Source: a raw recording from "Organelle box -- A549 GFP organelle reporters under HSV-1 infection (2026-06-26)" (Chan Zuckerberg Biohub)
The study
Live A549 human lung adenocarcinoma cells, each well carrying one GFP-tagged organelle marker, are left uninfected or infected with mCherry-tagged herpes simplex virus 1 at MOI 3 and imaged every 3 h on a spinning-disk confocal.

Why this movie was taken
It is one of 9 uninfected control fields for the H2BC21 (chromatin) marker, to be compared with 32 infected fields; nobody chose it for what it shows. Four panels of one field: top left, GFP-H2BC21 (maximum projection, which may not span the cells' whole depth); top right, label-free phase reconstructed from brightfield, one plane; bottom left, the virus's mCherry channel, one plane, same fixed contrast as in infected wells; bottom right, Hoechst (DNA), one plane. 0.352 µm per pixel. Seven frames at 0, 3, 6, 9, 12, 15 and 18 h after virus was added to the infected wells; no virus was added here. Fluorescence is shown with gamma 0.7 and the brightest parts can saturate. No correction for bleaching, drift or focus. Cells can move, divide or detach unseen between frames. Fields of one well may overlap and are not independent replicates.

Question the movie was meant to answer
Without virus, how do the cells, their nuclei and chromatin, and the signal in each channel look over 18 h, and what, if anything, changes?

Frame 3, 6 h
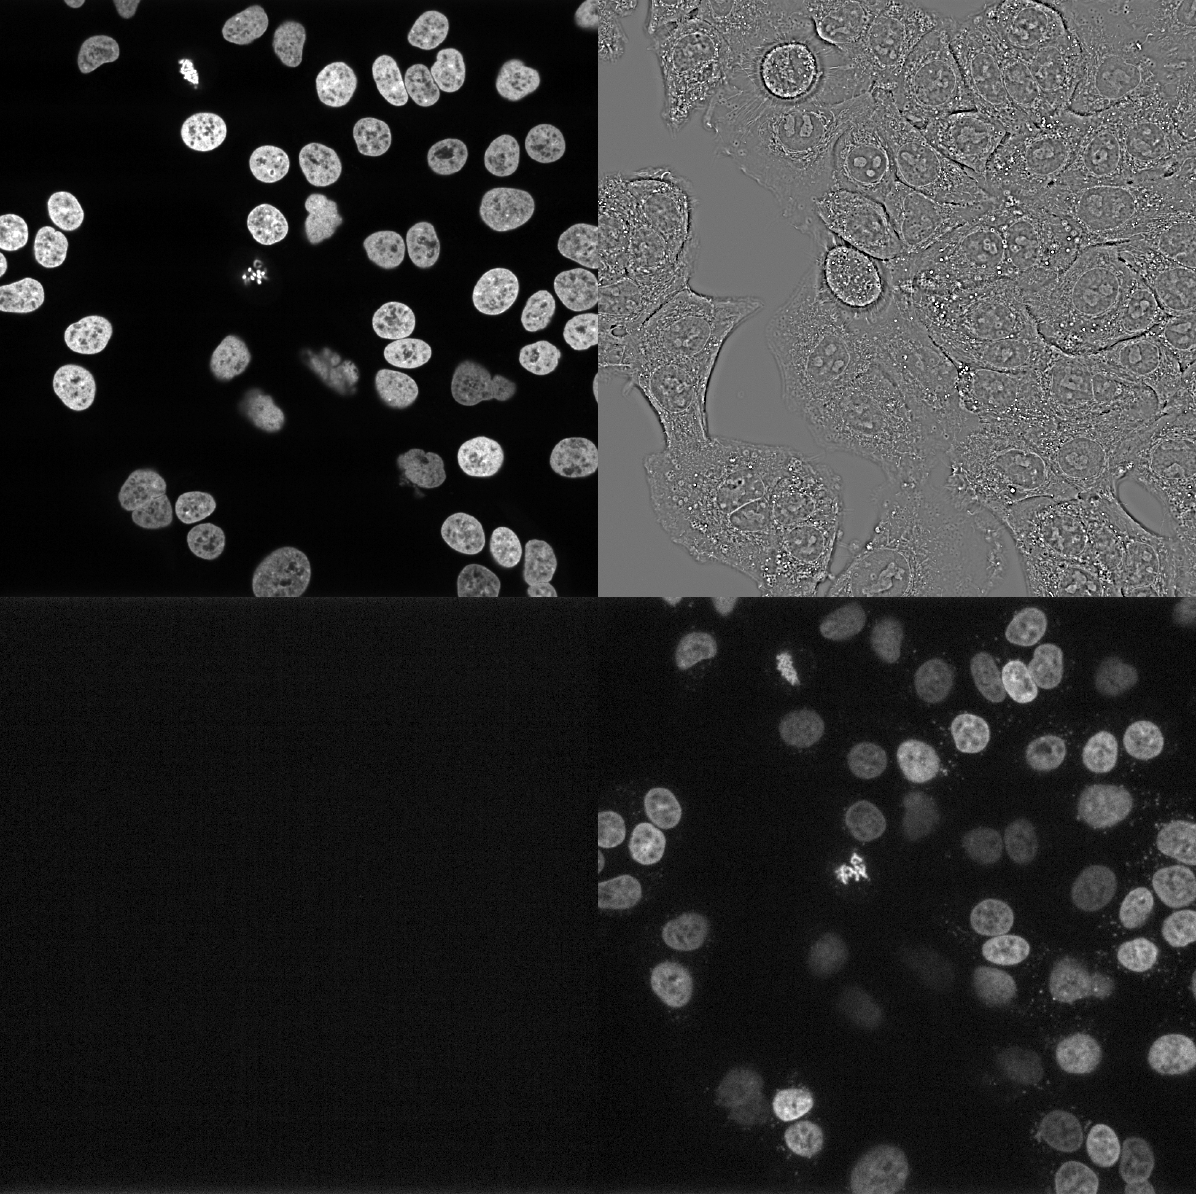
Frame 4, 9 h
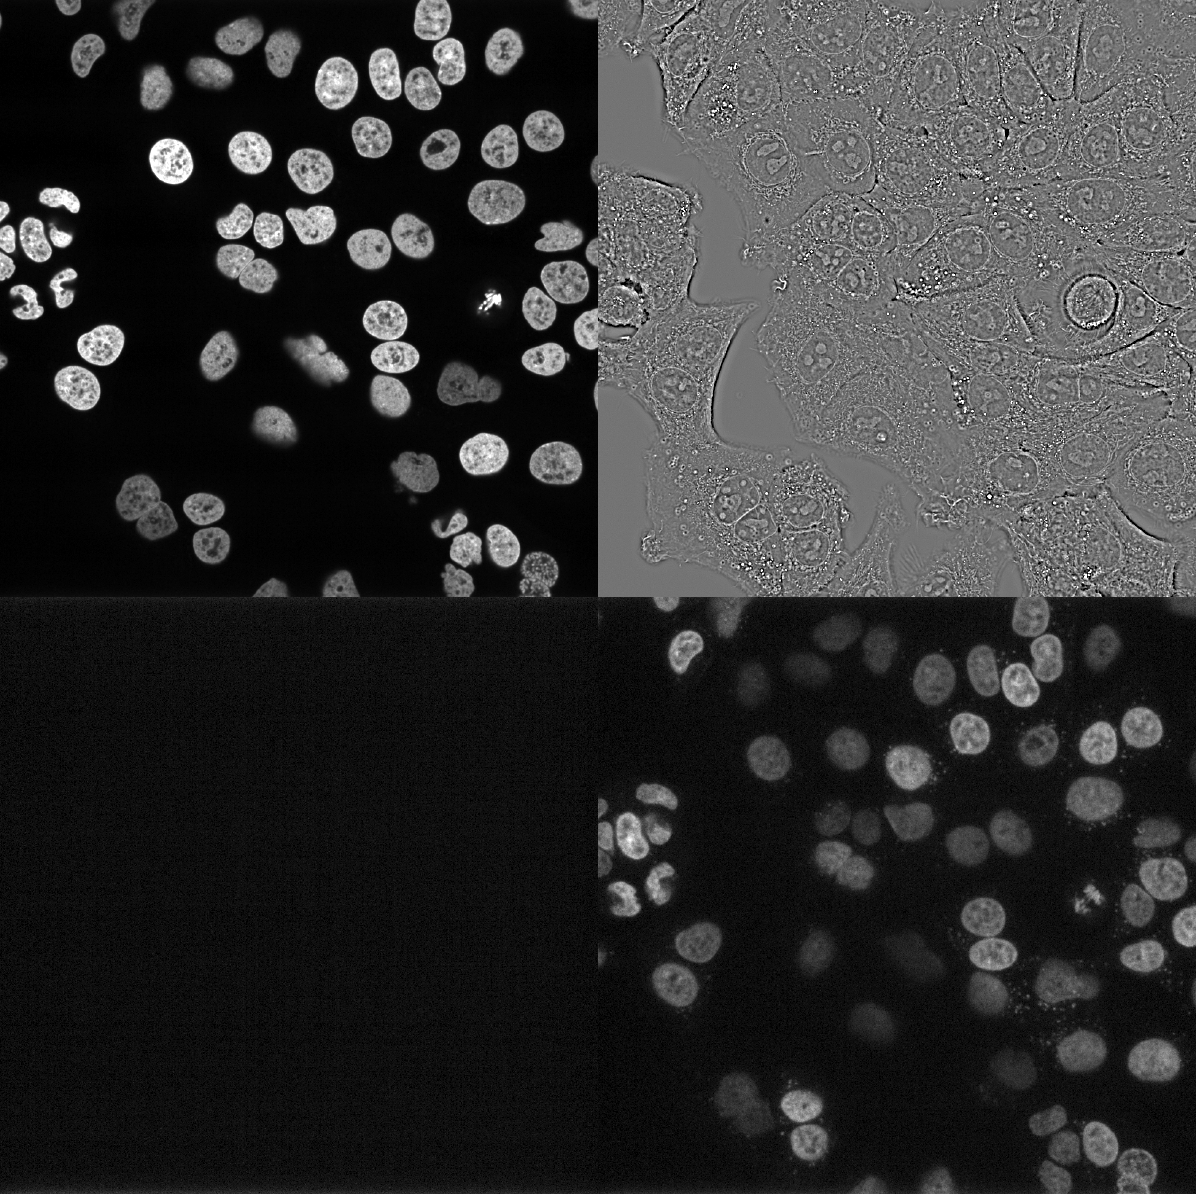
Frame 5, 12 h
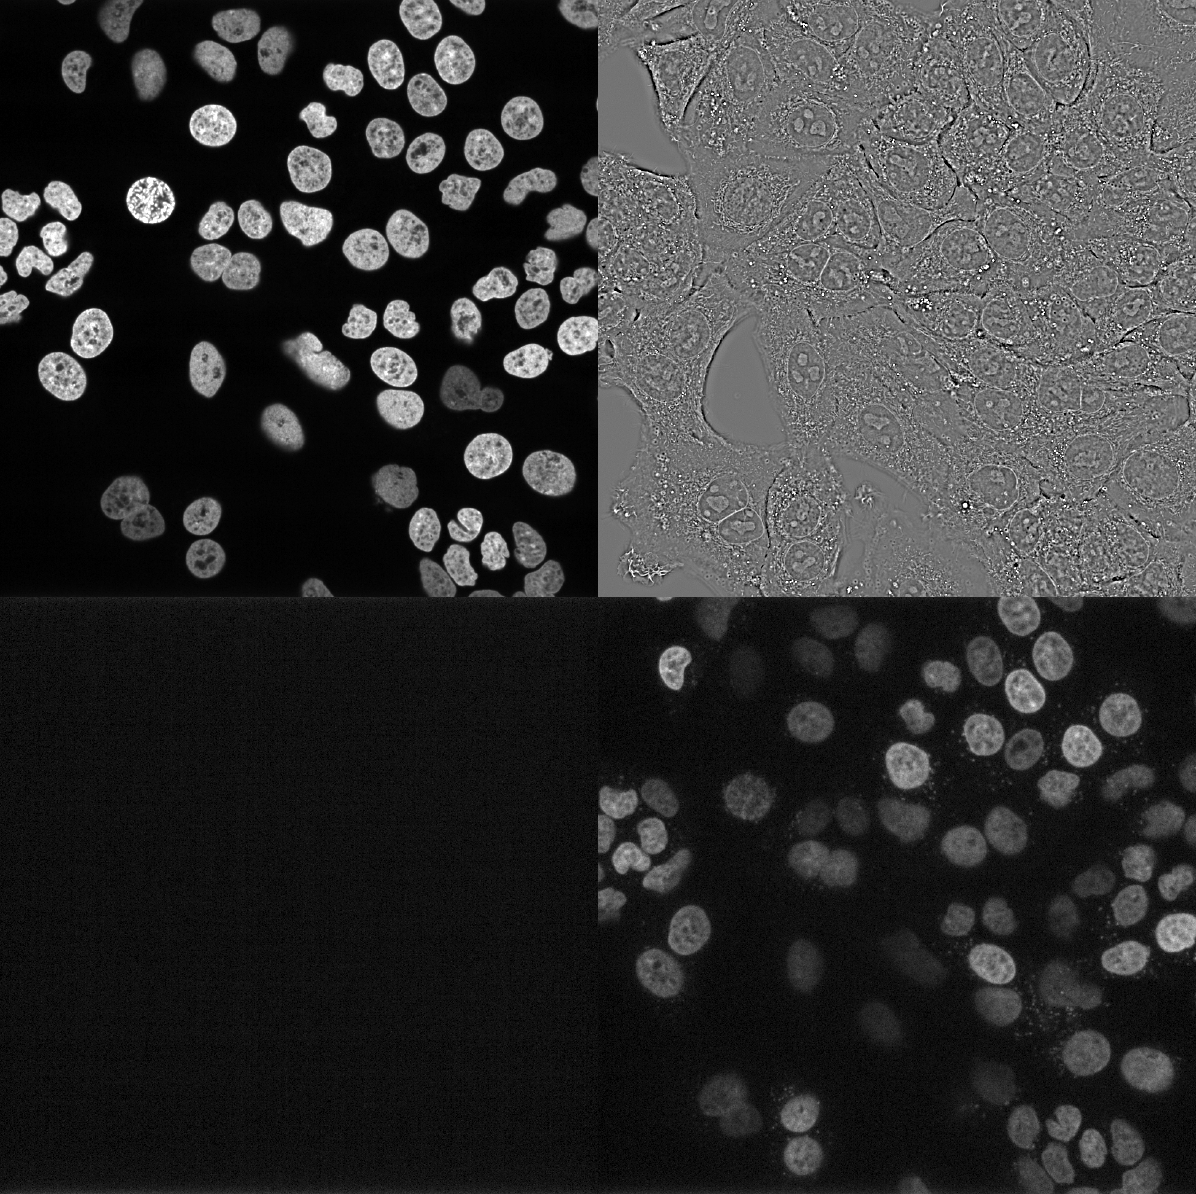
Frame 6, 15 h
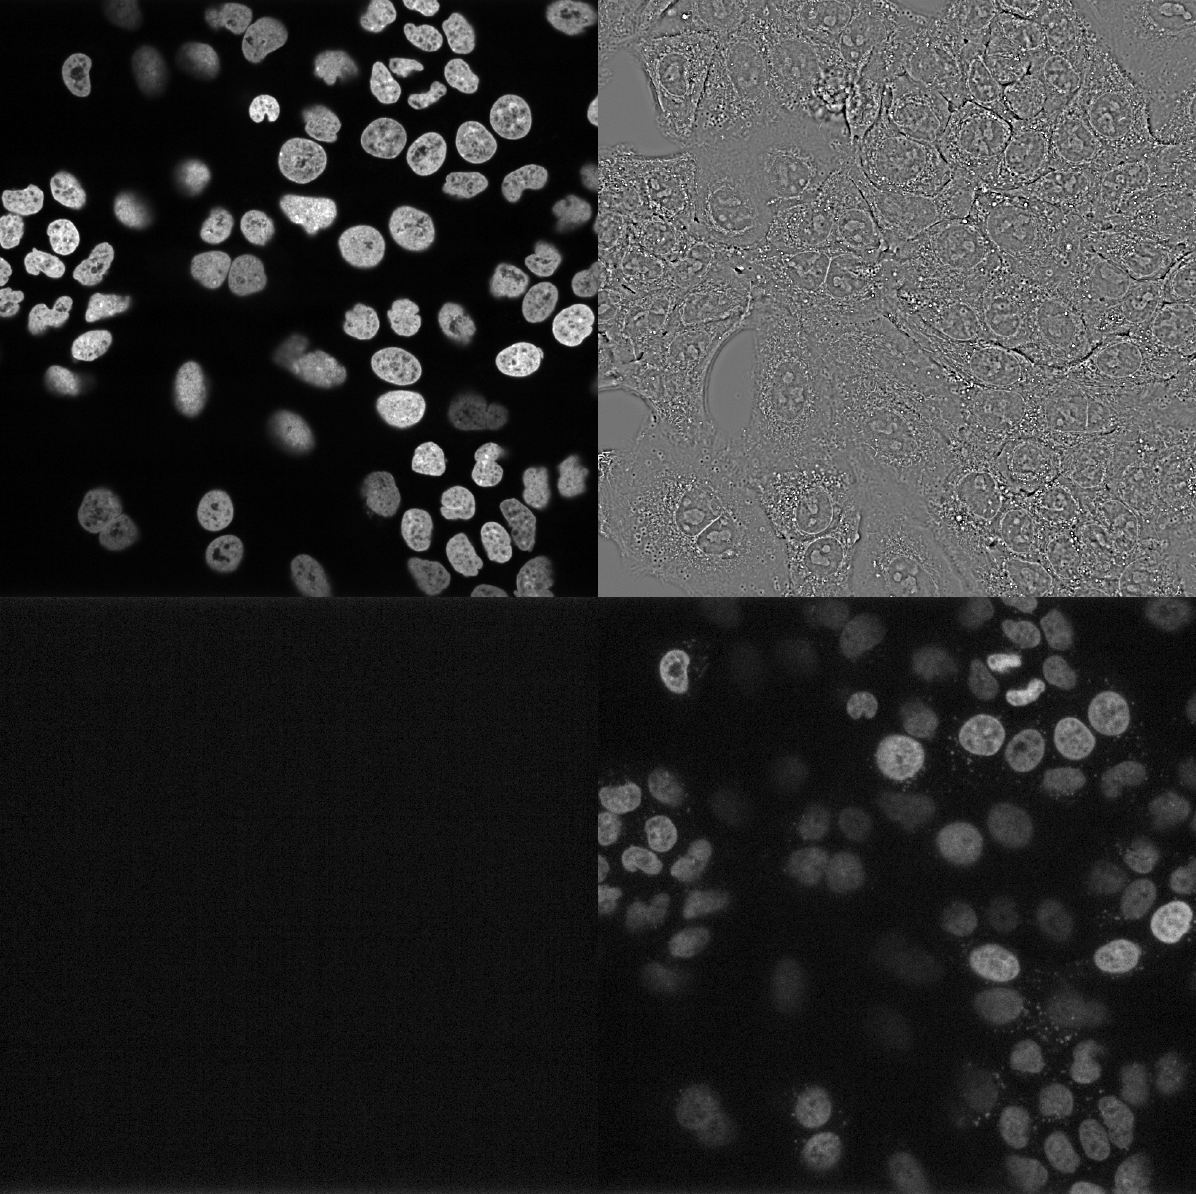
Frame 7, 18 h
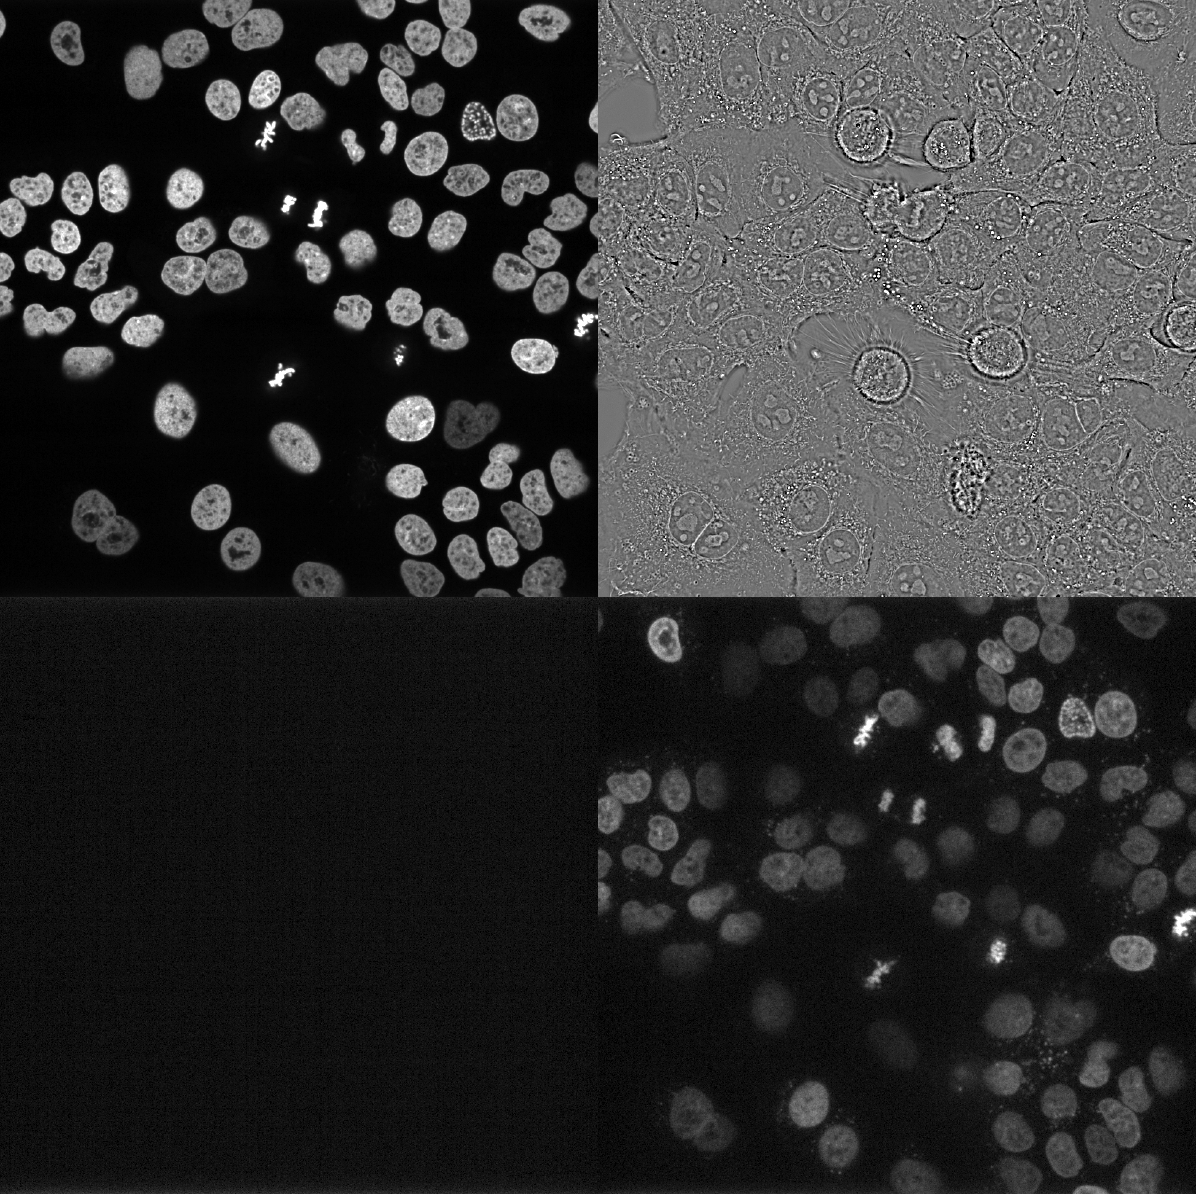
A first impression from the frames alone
Cytoplasmic Hoechst puncta seem to gather around the two cells with damaged-looking nuclei, one of which then dies. Seen: Hoechst dots without matching H2B lie around the mid-right lobed nucleus and are clearest at 12 to 18 h, while nuclear Hoechst falls. At 15 h a fainter patch of similar dots appears to surround the other lobed nucleus, which is lost by 18 h, leaving a dark granular body in phase. Both nuclei had lobes or small chromatin bodies beside them earlier. Inference: the puncta may mark a pre-death state such as dye in swollen lysosomes, mitochondrial DNA clumping or leaked nuclear DNA, rather than evenly spread debris. If so, the surviving lobed cell is at risk next. This is two cells and one death, and the 15 h patch is faint. The same dots could be mistaken for cytoplasmic viral DNA in infected wells.

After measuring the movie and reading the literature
Cytoplasmic DNA-dye dots did not predict cell death
Small blue-dye dots do cluster beside one two-lobed nucleus in this uninfected field, but 14 of 15 heavily dotted cells followed in four control fields were still present or appeared to have divided by 18 h, and the one cell that was lost was not unusually dotted.

The decisive test, the loss rate of dotted against undotted cells, could not be run: frames are 3 h apart and my automatic linker missed the one known loss. What follows rests on counts and on cells followed by eye.

The first reader saw Hoechst dots around two cells with odd nuclei and suggested they mark cells about to die. The dots are real: 71 to 184 per frame, against 7 to 30 in the inverted image, and none in the mCherry frames tested.

One of the two cells fits. Beside the bilobed nucleus there is an excess from 6 h, peaking at 25 spots at 12 h against a field median of 5, second highest of 220 nuclei across four control fields; by 18 h it has declined. Some dots may belong to neighbours. In phase the nucleus is two touching compartments with ordinary nucleoli, so damage is not shown. This cell is still present at 18 h.

The other cell was lost by 18 h, leaving a granular body; death is inferred. At 15 h it ranked tenth of 64 by count and twenty-first by density, although two stricter counts put it fourth.

Elsewhere, dots are present from 0 h in all five movies. Of 15 heavily dotted cells at 6 to 9 h, 14 had intact nuclei, apparent daughters or apparent mitosis at 18 h; one could not be followed. This speaks against a pre-death marker, but the fields share one well.

Some results complicate this. A touching pair with dim H2B is among the most dotted in two other control fields. Three other touching pairs are mostly at or below their field medians, and a dim pair has 0 to 7 dots. A link with some paired-nucleus cells is therefore open; a link with death is not supported.

The dots' identity is untested. They overlap weakly with phase-bright granules and do not fade with nuclear Hoechst, which suits lysosomes or lamellar bodies. Mitochondrial nucleoids and mycoplasma remain possible. There is no H2B peak at the dots, but the single-plane Hoechst and projected GFP make that comparison approximate.

The nearest paper opened, PMC12270630, describes host DNA dots mistaken for mycoplasma. The record does not mention puncta. What remains is a caution: such dots occur in these uninfected fields and at 0 h in one infected field, so alone they should not be read as viral DNA.

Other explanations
Identity of the dots (no marker or unstained control, so unresolved; rough odds):
1. Dye in, or autofluorescence of, lysosomes or lamellar bodies (about 40%). For: slight overlap with phase-bright granules (phase DoG 4.6 and 6.8 at spots, -2.3 to 2.4 at shifted positions); contrast does not fall with nuclear Hoechst. Against: overlap is weak.
2. Mitochondrial nucleoids (about 35%). For: small, cytoplasmic. Against: tens per cell, where hundreds of nucleoids are expected; no marker.
3. Mycoplasma (about 15%). For: extranuclear dots in all three wells opened would need only one contaminated stock. Against: patchy, perinuclear, partly over granules. Not excluded without PCR.
4. Leaked chromatin (under 5% for the general dots). H2B DoG at spots is -0.5, so no H2B peak; but it is less negative than at shifted positions (-2.0 to -2.5), which goes mildly against me, though spots avoid nuclear edges. B's own H2B bodies are separate and real.

Meaning of the dots:
5. Pre-death state (about 4%). For: B had some dots at 15 h, then was lost; 1 of 1 loss. Against: B unexceptional on most measures; 14 of 15 dotted cells accounted for; A is alive at 18 h. Needs a loss rate in dotted against undotted cells, which I could not obtain.
6. A dim-H2B, paired-nucleus cell type with more dots (about 15%). For and against as above.
7. Focal-plane selection. The Hoechst panel is a single plane; contributes, but does not explain all of A's excess.

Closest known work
Nearest opened: PMC12270630 (passages). Same: extranuclear Hoechst dots on cells, and host cytoplasmic DNA that mimics mycoplasma. Differs: contaminated B16 and MDA-MB-231; it says mtDNA is insufficient to interfere, which counts against my rival 2.
PMC6143240 (opened, passages): DNA dyes such as DAPI and SYBR Green image nucleoids in live cells, and nuclear glare hides them. Differs: SYBR Gold, HeLa/HEK, SIM.
PMC6952905 (opened, passages): extranuclear DAPI/Hoechst signal is hard to read as mycoplasma.
PMC5595809 (not opened; abstract opening): several hundred nucleoids per human cell.
PMC11468280 (not opened; abstract opening): Hoechst in long live imaging.
Left as new: only a local excess beside one A549 cell. No paper found in five searches links such dots to later death of single A549 cells.

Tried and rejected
Nuclear solidity as a test of lobing: below 0.93 gave 1.44 spots per nucleus-frame (n=70), 0.96 or above 2.12 (n=802). Not used, since splitting touching nuclei scored A as 0.93 to 0.98.
Automatic loss detection: missed B, so not used. Most flagged steps were not inspected, so other losses may exist.
A second granular phase body at 15 h near (240, 95) had no Hoechst puncta; whether it was dying is unclear.
The rise from 71 to 184 spots between 3 and 6 h is not read as biology: focus and nuclear haze change.
Projection: GFP is a maximum projection while Hoechst and phase are single planes, so the Hoechst dots cannot be produced by projection, but dots above or below the plane are missed, counts depend on focus, and overlap with H2B or phase is only approximate. Display: gamma, downscaling and gain affect which dots are visible; A's rank holds at 4 to 9 sigma. Three-hour gaps leave fates between frames unseen.

